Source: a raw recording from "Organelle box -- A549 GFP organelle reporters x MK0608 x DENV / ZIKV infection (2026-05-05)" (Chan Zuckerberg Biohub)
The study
Live human A549 lung adenocarcinoma cells carrying one GFP organelle marker and one mCherry virus reporter are filmed with or without dengue or Zika virus, and with MK-0608, an inhibitor of viral genome replication, or its solvent DMSO.

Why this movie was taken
It is one of 16 fields of well B3, uninfected and given MK-0608 at 30 µM; uninfected DMSO fields (well B2) are the vehicle comparison. Nobody chose it for what it shows. Four panels of one field: top left, GFP-SEC61B (endoplasmic reticulum), a maximum projection that may miss part of the cells' depth; top right, label-free phase, one plane; bottom left, mCherry pAL40, a DENV infection sensor (from general knowledge, such sensors sit in the endoplasmic reticulum and enter the nucleus when cut by viral protease); bottom right, merge, GFP green, mCherry magenta. Spinning-disk confocal, 0.353 µm per pixel. Four frames, at 0, 6, 12 and 18 h after the first; cells can move, divide or detach unseen between them. Fluorescence is reduced in size, with gamma 0.7 and fixed contrast; the brightest parts can saturate. Bleaching, drift and focus are uncorrected.

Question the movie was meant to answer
Without virus but with the drug, what do the cells, the endoplasmic reticulum marker and the sensor look like, and does any of this change over 18 h?

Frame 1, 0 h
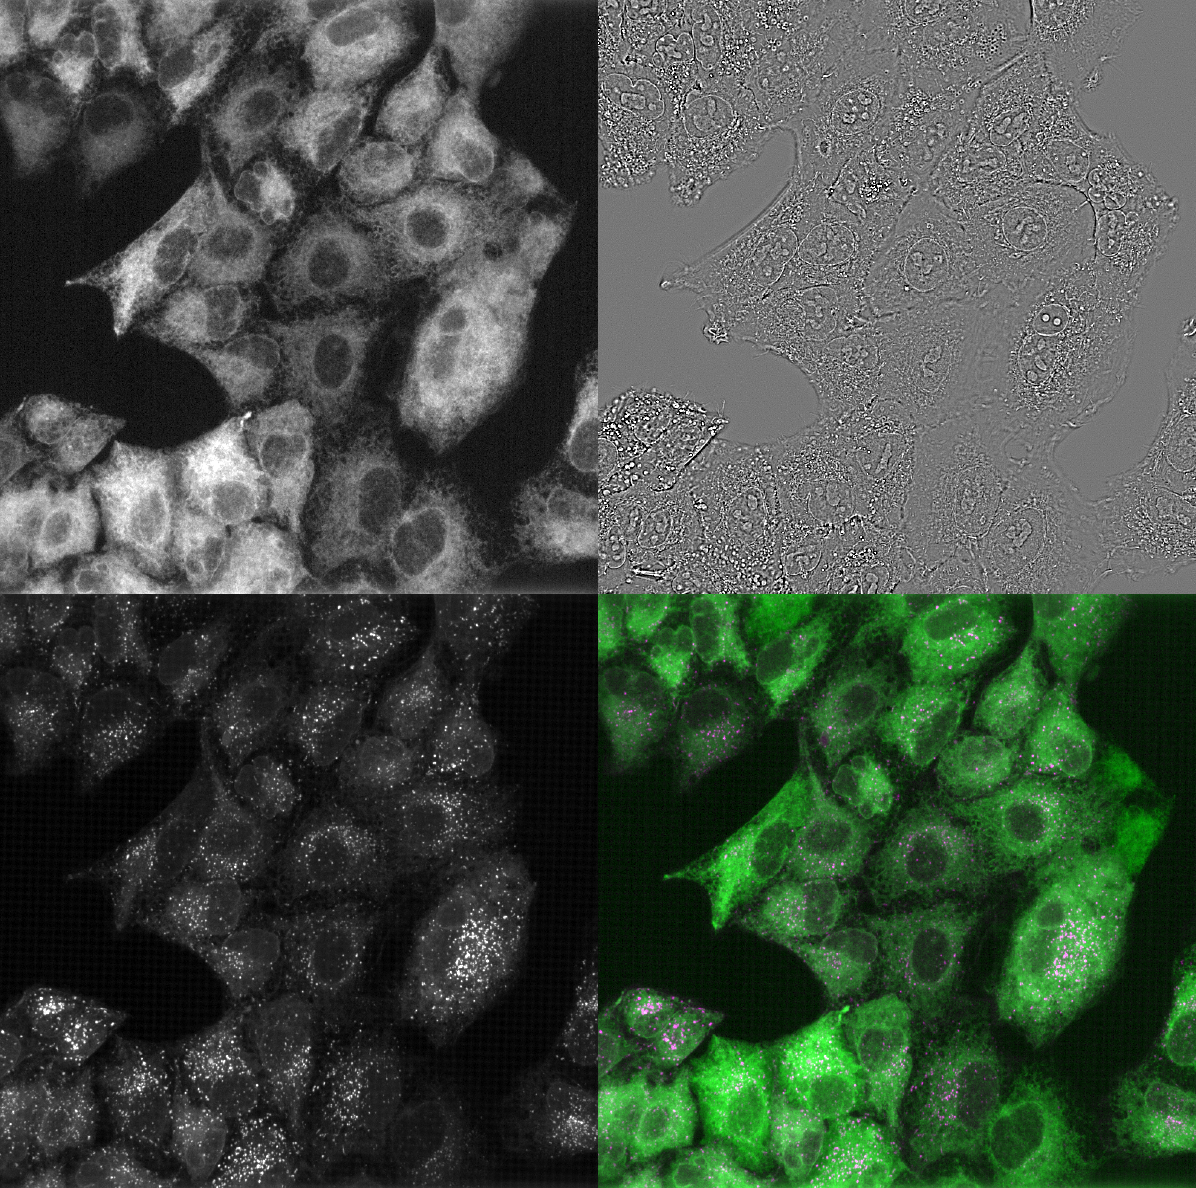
These A549 cells are building and maintaining a continuous endoplasmic reticulum. SEC61B, a subunit of the translocon through which new proteins enter the ER, marks a dense sheet-like region around each nucleus, the nuclear envelope rim, and a lacy tubular network thinning toward the cell edge. Expression differs several-fold between neighbours. Dengue and Zika normally remodel this membrane into replication sites. MK-0608, a nucleoside analogue, is known to block the viral RNA polymerase once converted to its triphosphate (PMC4862633); with no virus, only its effects on the host can show.

At this first time point, most cells are spread and attached in epithelial patches, with intact nuclei and prominent nucleoli in phase. A cell bordering a gap extends pointed processes containing ER. The sensor shows no strong nuclear accumulation, as expected without viral protease. It has two pools: a dim one that follows the SEC61B network and nuclear rims, holding most of the signal, and bright puncta, often beside the nucleus, holding roughly a quarter. The puncta are probably lysosomes or related vesicles, since mCherry resists acid (PMC3931630), though aggregates would look similar. Two SEC61B-positive cells at the right-hand patch edge carry no sensor above cell-free background, so the ER pool is not GFP bleed-through.

Some cells stand out already: several have lobed or clustered nuclei, a very large cell has two nuclei, and granular cells at a patch edge hold clumped sensor. Vehicle-treated fields also contain lobed nuclei and granular cells at 0 h, so such features do not need the drug.

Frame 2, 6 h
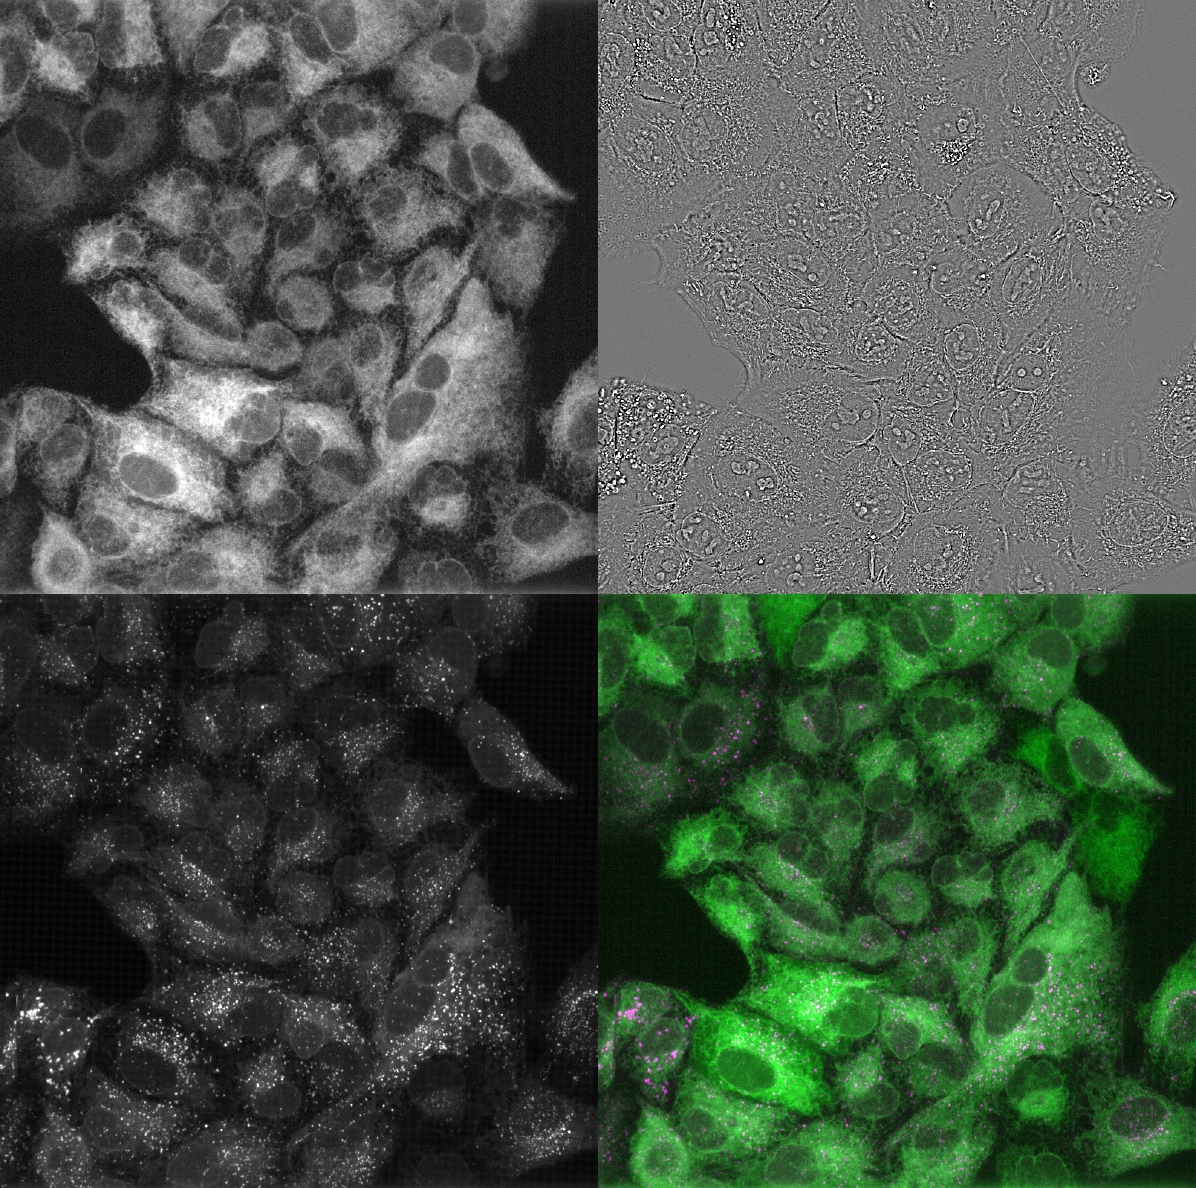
The epithelial sheet is closing its gaps: cells have spread and migrated into open substrate, so the upper-left patch now joins the central one and the left-hand bay has shrunk. The area without SEC61B-labelled cells falls by about half, from roughly a quarter of the field to an eighth. The middle of the field holds more, smaller, tightly packed cells. Division and immigration could both contribute, but six-hour sampling shows neither directly. The very large binucleate cell has flattened, so both nuclei now show clearly; it has advanced into the gap beside it and sent a long ER-filled process between neighbours, so it remains motile.

SEC61B still marks dense perinuclear ER, nuclear envelopes and peripheral tubules, without widespread collapse or vacuolation. Several crowded cells have lobed or clustered nuclei, more conspicuous than before. Abnormal division, squeezing by neighbours or overlap in projection could explain this. Vehicle fields at 6 h contain similar nuclei, so the shape itself is not specific to the drug; whether it is more frequent here would need counting.

The sensor keeps its bright puncta over a dim ER pool that outlines the nuclear envelopes, with no strong nuclear accumulation. The granular edge cells remain attached, still holding sensor clumps.

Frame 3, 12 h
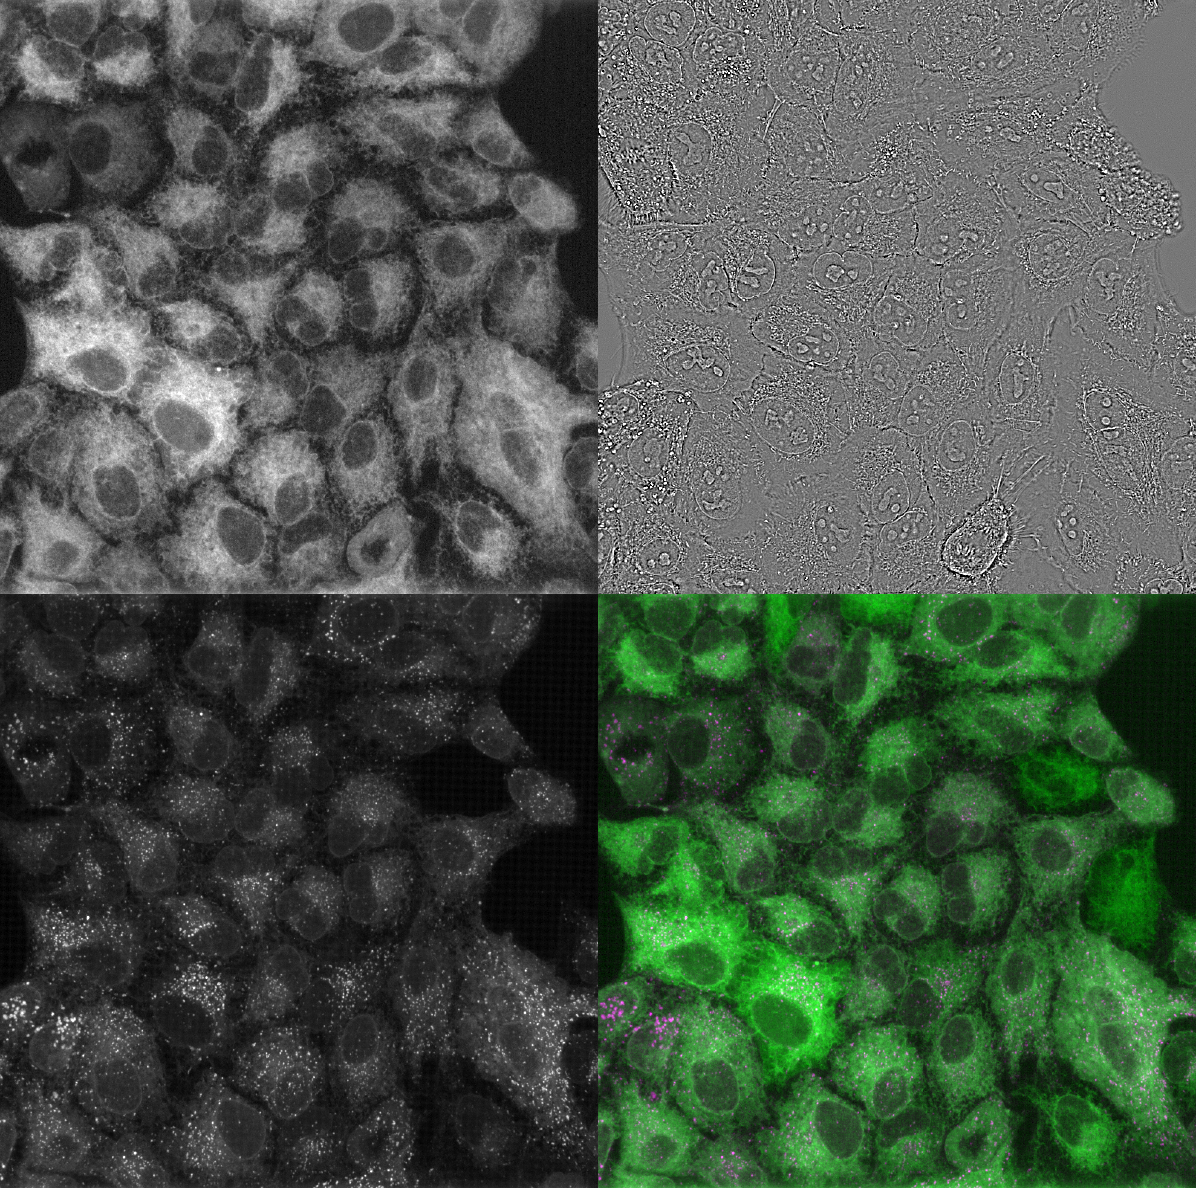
At least one cell is now dividing, the first direct sign that proliferation continues under 30 µM MK-0608. Near the lower edge, a cell has rounded up on retraction fibres, and its ER forms a smooth peripheral band around an irregular cleared centre with no nuclear-envelope rim. This fits mitosis, when ER is kept out of a zone around the spindle and chromosomes (PMC9066052). A dim cell at the left has a similar bar-shaped clearing and is probably mitotic too. Whether either divides normally, or is delayed, cannot be judged from one frame.

The sheet also keeps closing its gaps: strongly SEC61B-expressing cells now fill most of the left bay, and the large cell, still binucleate, has carried its nuclei about 30 µm toward the right-hand gap, withdrawing its long process and reaching ER-filled arms ahead. At the upper right, two compact granular cells stand where one spindle-shaped cell bordered the gap at 6 h; they may be its daughters, or a neighbour may have moved in. Interphase cells keep perinuclear ER and peripheral tubules. Lobed or clustered nuclei persist in several central cells.

The sensor keeps its ER pool and puncta without strong nuclear accumulation, though the puncta are dimmer on average than at 0 h. The granular left-edge cells still hold large clumps, and there is no sign of widespread toxicity.

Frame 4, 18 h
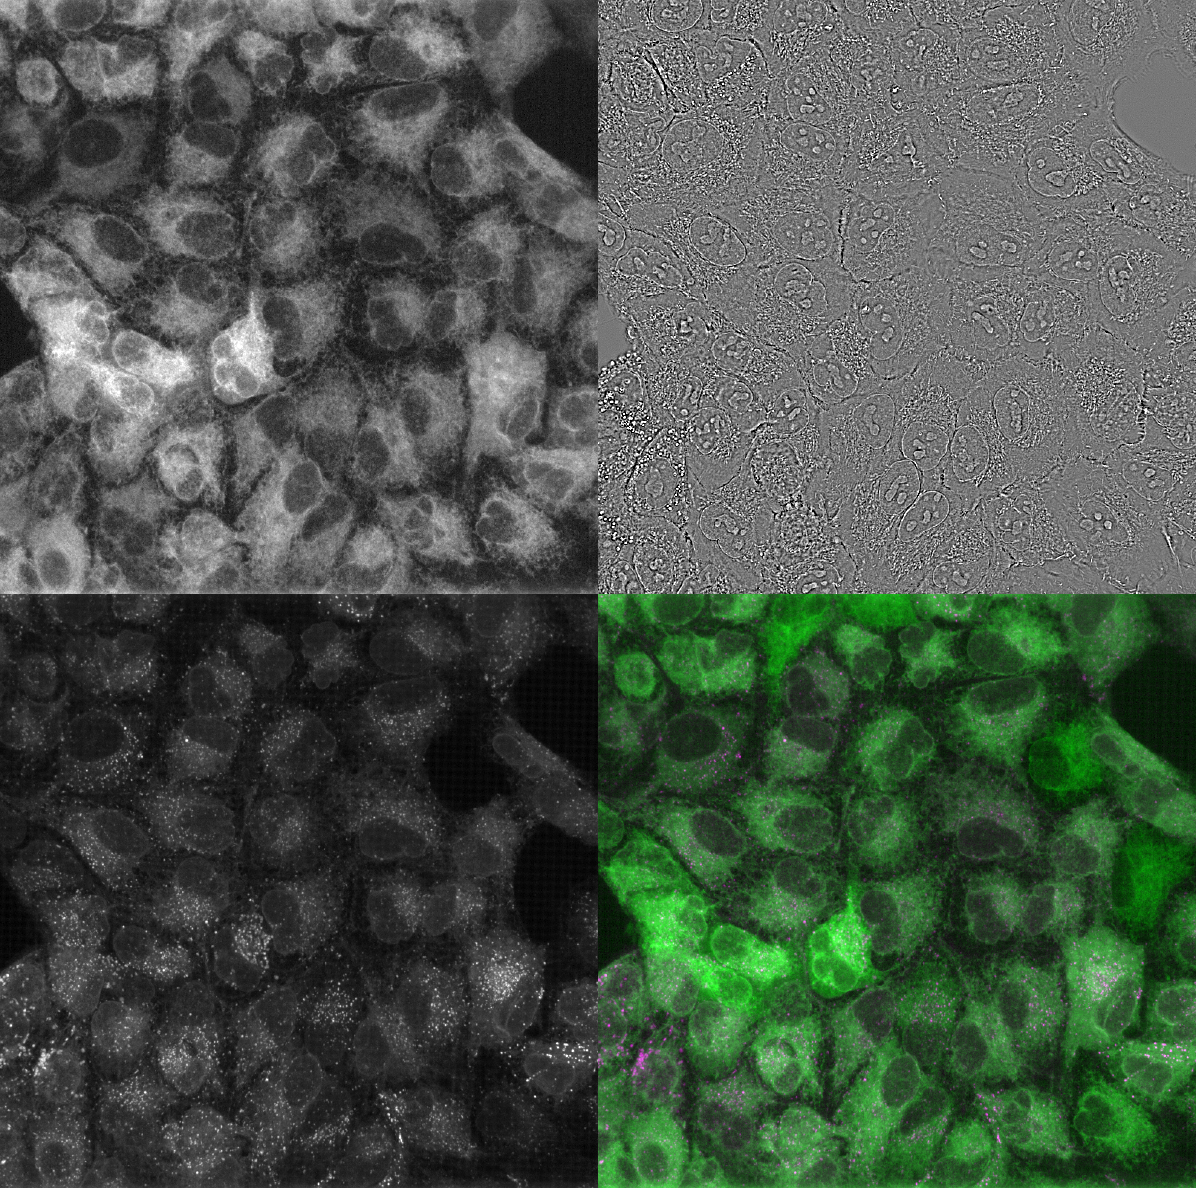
The A549 cells have probably continued dividing while packing more tightly; nuclei in the field, counted by eye, have risen from roughly 45 at 0 h to roughly 60. The rounded mitotic cell near the lower edge is gone, with spread interphase cells in its place, and the dim mitotic candidate at the left has given way to interphase nuclei. Where two large, strongly SEC61B-expressing cells each had one oval nucleus, a cluster of smaller strong expressers now stands, suggesting unseen divisions, although migration could contribute. Several have lobed or clustered nuclei; one compact cell shows about three rounded nuclear profiles and trails a thin ER-filled process. Recent exit from mitosis, missegregation or lobing of a single nucleus could explain this. Vehicle fields hold similar nuclei, so a drug effect could only be one of frequency.

The two granular cells at the upper right have apparently flattened and elongated along the remaining gap. A smaller cell with two overlapping nuclear profiles and sensor puncta gathered beside them is probably the binucleate cell, now contracted. Interphase ER remains perinuclear and reticular, without widespread collapse.

The sensor is not enriched in nuclei. Its puncta are as dense as at 0 h but dimmer by about a third, while the ER pool has not faded, as would happen if old sensor bleached in vesicles while new sensor refilled the ER. Vehicle fields show the same trend. The granular left-edge cells persist. Two SEC61B-positive cells near the right-hand gap still show no detectable sensor and could not report infection.

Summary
These uninfected A549 cells kept a continuous endoplasmic reticulum while spreading, migrating and dividing in MK-0608. SEC61B, part of the translocon that passes new proteins into the ER, marked dense perinuclear ER, nuclear envelopes and a peripheral tubular network in interphase cells at every time point. At 0 h the cells formed patches separated by open substrate. By 6 h they had advanced into the gaps, and smaller, tightly packed cells occupied the centre. At 12 h a rounded cell on retraction fibres had cleared ER from its middle, fitting mitosis; a second cell was probably mitotic. By 18 h both were gone, the sheet was nearly closed, and nuclei counted by eye had risen from roughly 45 to roughly 60, with a cluster of strong SEC61B expressers suggesting unseen divisions.

The sensor had a dim pool following the ER and bright puncta, probably lysosomes or related vesicles, without strong nuclear accumulation. That fits the absence of viral protease; a comparable ER-anchored sensor enters nuclei from about 8 h after dengue infection (PMC9640912). Lobed or clustered nuclei were present from 0 h and more conspicuous from 6 h.

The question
Largely answered for appearance. All four frames show attached cells with reticular, perinuclear ER and a sensor in ER and puncta, not enriched in nuclei, so this field gives a baseline without widespread ER collapse or sensor activation. The changes over 18 h are gap closure (0 to 6 h and onward), crowding, probable mitosis (12 h) and dimmer puncta. The puncta fell by about a third in brightness at unchanged density, while the ER pool did not fade and fine SEC61B detail held, so lost focus is unlikely; bleaching of old sensor in vesicles, with new sensor refilling the ER, would fit.

Three vehicle fields show the same reticular ER, lobed nuclei, rounded cells fitting mitosis, gap closure and puncta dimming, so nothing here is visibly specific to the drug. A change in growth rate or in the frequency of odd nuclei is still possible: one well each was compared and density differed. Six-hour gaps hide division outcomes and brief stress, and without infection neither sensor responsiveness nor antiviral activity is tested.

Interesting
1. Lobed, clustered or multiple nuclei recur, including a binucleate cell at 0, 6 and 12 h and a compact cell with about three nuclear profiles at 18 h. They could reflect chromosome missegregation, failed cytokinesis or crowding. Their presence is fairly sure, and vehicle fields contain them too, so they are probably part of this cell line; some may be overlap in projection. Test: blinded counts against DMSO at matched density, with a DNA marker and imaging every few minutes.

2. Granular cells at the left edge hold unusually large sensor clumps from 0 to 18 h without detaching. This could mean lysosomal overload, senescence or aggregation. The persistence is clear, though single-cell identity is less so. Granular cells also occur in vehicle. Test: LAMP1 and LysoTracker staining and a senescence assay.

3. Two cells near the right-hand gap express SEC61B with no sensor above cell-free background in every frame. They probably lost or silenced the reporter, and would be missed as infected; sensor-poor cells occur in vehicle too. I am confident of the absent signal but not of its cause. Test: sort them, genotype the reporter, then infect and stain for viral antigen.

